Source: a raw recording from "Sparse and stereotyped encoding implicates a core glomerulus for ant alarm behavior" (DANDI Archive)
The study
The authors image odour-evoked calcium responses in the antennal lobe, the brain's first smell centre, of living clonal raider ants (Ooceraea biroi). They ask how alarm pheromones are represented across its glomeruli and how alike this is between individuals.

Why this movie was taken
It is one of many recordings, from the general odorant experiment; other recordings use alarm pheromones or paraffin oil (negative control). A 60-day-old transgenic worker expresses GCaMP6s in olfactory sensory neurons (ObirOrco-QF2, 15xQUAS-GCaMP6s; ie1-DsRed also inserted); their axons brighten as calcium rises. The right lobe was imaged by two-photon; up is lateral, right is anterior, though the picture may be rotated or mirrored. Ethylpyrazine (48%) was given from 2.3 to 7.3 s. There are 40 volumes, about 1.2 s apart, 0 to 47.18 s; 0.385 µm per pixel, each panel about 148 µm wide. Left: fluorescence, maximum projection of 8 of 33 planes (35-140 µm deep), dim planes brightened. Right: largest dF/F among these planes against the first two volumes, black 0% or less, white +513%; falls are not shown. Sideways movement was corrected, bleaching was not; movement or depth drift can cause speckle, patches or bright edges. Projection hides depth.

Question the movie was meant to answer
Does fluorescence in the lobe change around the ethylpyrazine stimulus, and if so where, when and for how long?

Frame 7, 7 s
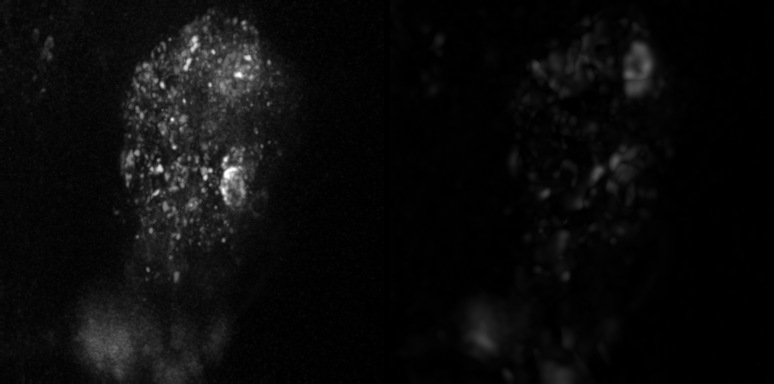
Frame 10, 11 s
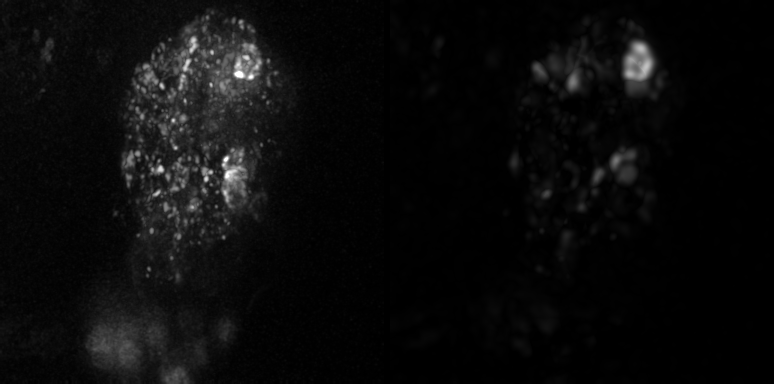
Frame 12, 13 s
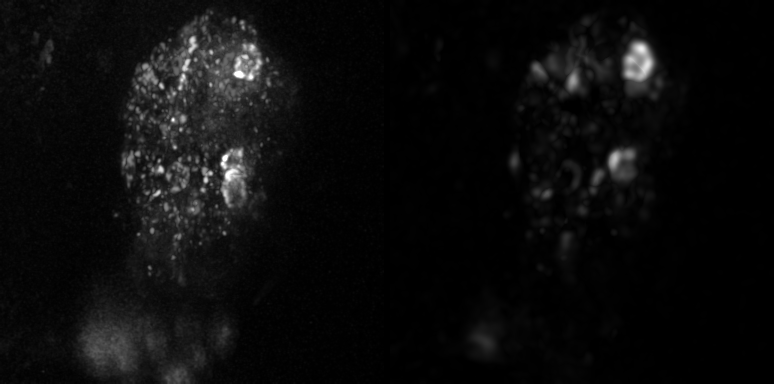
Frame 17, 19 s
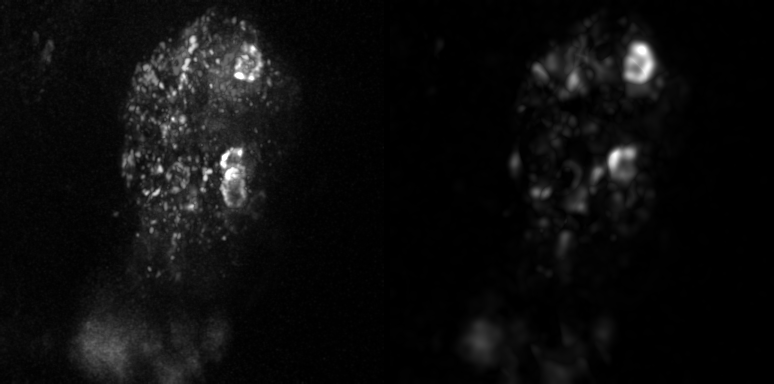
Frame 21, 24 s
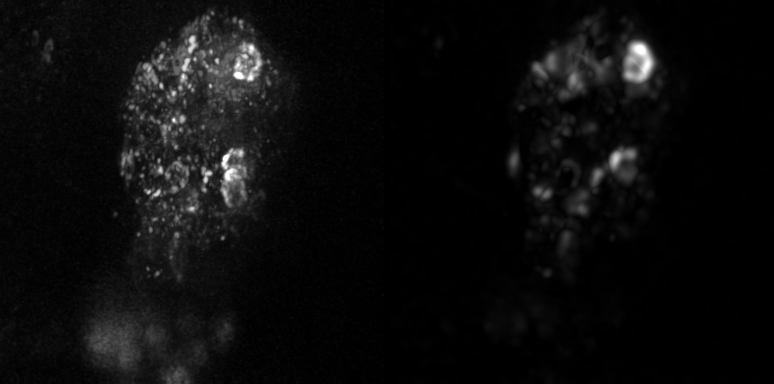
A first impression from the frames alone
Sensory-terminal signal in one glomerulus becomes a plateau lasting about 40 s after a 5 s odour pulse. Seen: the body is nearly dark to 5 s, appears at 6 s, keeps rising after the pulse ends at 7.3 s, is highest near 28 s and loses only about a sixth by 47 s (measured in the notes). Raw GCaMP6s brightens in the same knot, and the signal survives the 30 s movement. Established: GCaMP6s decay alone should take seconds at most. Inference: the neurons keep firing because strong odour lingers or receptors close slowly, or the terminals clear calcium slowly or are overloaded. A plateau in one site beside others that fade argues against lingering odour as the whole cause, unless this receptor is much more sensitive.

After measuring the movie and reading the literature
Ant smell-centre signal outlasts brief odour by 40 s
After a 5-second puff of concentrated ethylpyrazine, one cluster of smell-nerve endings in an ant's brain kept brightening for about 20 seconds and was still bright when the film ended; this was clear in 2 of 4 recordings with that odour (2 of 3 ants), and missing in another recording of the same ant.

Missing tests first: no single planes, second colour, paraffin-oil movie, trial order or odour measurement was available, and the same ant's other ethylpyrazine recording came out against a reliable effect.

Seen. After 5 s of 48% ethylpyrazine, a ring-shaped site at the anterior-lateral end of the lobe is up 28% at odour end, peaks at +117% near 27 s and keeps 84% of that peak when the film ends. The first reader's numbers hold, with two corrections. The tissue shifts at frame 3, after the two baseline frames, so early speckle and part of every dF/F value are artefact. A second anterior site is also long-lasting, ending at 54-67% of its peak.

Movement is an unlikely cause: the gradual rise starts 3-4 s after the shift, surroundings are nearly flat, the ring keeps its shape and the 30 s movement leaves it undisturbed. Its change, 0.92, exceeds all 350 random lobe spots, though the best reached 0.76. Max projection cannot easily create this, but could dilute it or hide a thin ring in another trial; slight clipping could flatten its top.

Count. Clear in 2 of 4 ethylpyrazine recordings and 2 of 3 ants. The second ant's ring peaks at 22 s and ends at 57%; whether it is the same glomerulus is not established. A third ant is ambiguous. The first ant's other recording shows nothing (-0.0). With isopropanol that ant shows no rise here, but another site switches on about 4 s after odour end and climbs until 35 s, so slow rises are not peculiar to ethylpyrazine. A brief ethanol response elsewhere is too noisy to be more than a weak decay control.

Untested: the cause. Long terminal calcium is favoured (about 40%): fly terminals stay active about 40-90 s after 5 s of odour and weaken on repetition, yet the same paper reports a fast fall after a 2-minute odour. Slow receptor closing (about 28%) has a fly precedent likened to pyrazines, but that firing peaks at once. Lingering odour (about 22%) is weakened, not excluded.

The source paper could not be opened; its follow-up mentions slower decline only for 3-hexanone, in passages read. Nearest opened paper: PMC3226658. What is left as new is an ant example whose presence varies between recordings: a new case of a known kind, of moderate interest.

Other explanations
1. Persistent firing because the receptor closes slowly, about 28%. For: fly Or42b neurons fire for minutes after 0.5 s of particular odours, receptor- and odour-specific, and the authors liken this to pyrazine ligands of Or33a/Or59b (PMC4735300). Against: that firing peaks at once then settles, whereas this signal climbs for 20 s; absence in the same ant's other trial needs masking by earlier exposure, which is untested here.
2. Odour lingering in the tubing or on the antenna at 48%, about 22%. For: high dose; slow second site; slow climb; no odour measurement available. Against: sites decay at different rates (a more sensitive receptor could explain that); the same ant's other trial shows nothing at this site.
3. Tissue moving in depth, about 5%. For: a real shift at frame 3, and no second colour. Against: the rise begins about 3-4 s after that shift and is gradual; surroundings are nearly flat; the second ant's ring appears from a stable baseline (correlation 0.89).
4. Ailing or calcium-overloaded terminals, about 5%. For: in the same ant with isopropanol, a different medial site switches on at 10.9-12.1 s, after odour end, and climbs until about 35 s, so slow, lasting rises are not peculiar to this odour or site. Against: onset near the odour in two ants.

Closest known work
Nearest: PMC3226658 (opened by search words): fly sensory axon terminals; 5 s odour, calcium for about 40-90 s, partly store-dependent, reduced on repetition. Same: cell part, pulse length, approximate duration. Differs: fly, aequorin, other odours, and no single-site plateau in the passages read.
PMC4735300 (opened): fly Or42b neurons fire for minutes after 0.5 s; cites pyrazine ligands acting alike (Montague et al. 2011, not opened). Same: long response in one receptor type. Differs: electrophysiology, other odours.
PMC5960692 (opened): prolonged responses in fly sensory axons, but in most glomeruli back to baseline within 20 s.
PMC2841603 (opened): ant (Camponotus) projection neurons return over several seconds, some with a prolonged tonic part; 1 s odour, second-order cells.
PMC4994068 (opened): strong odour prolongs fly sensory firing; terminal inhibition sharpens it.
PMC6038709 (opened): a sodium/calcium exchanger restores calcium in fly sensory neurons.
PMC11265976 (opened): same ant species and method; slower 3-hexanone decline in old ants.
PMC6581506 (abstract only): sustained calcium in fly sensory terminals.
LEFT AS NEW: an ant example, with ethylpyrazine, at single-site resolution, and its absence in another trial.

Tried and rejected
Movement as the cause: the frame-3 shift is real and contaminates dF/F, but precedes the rise. Repeated frames and whole-lobe brightening: not supported. Saturation: small, but clipping inside the ring was not measured. Site already bright in the same ant's other trial: not supported; site-to-medial-lobe ratio is about 1.8 in the main movie and 2.0 there, with no bright ring, though display gains limit this.
PROJECTION: eight of 33 planes, 15 um apart, were max-projected after dim planes were brightened. This dilutes dF/F, could hide a ring about 15 um wide in the trial where it is missing, and could mix depths. It could not by itself create a ring rising in time with the odour, but the plane-by-plane test the claim needs could not be run. The 47 s excerpt ends before recovery, so total duration is unknown.
Decay control: the ethanol transient in another ant (about +62-66% at 5-10 s, then +15 to +29% at 19-22 s, with single frames up to +52% at 18 s) is noisy because that movie moves, so it is weak evidence that this preparation can report decay.
Tests that could not be run: trial order, all three repeats, paraffin oil, second colour, lower dose, odour measurement, antennal recording.

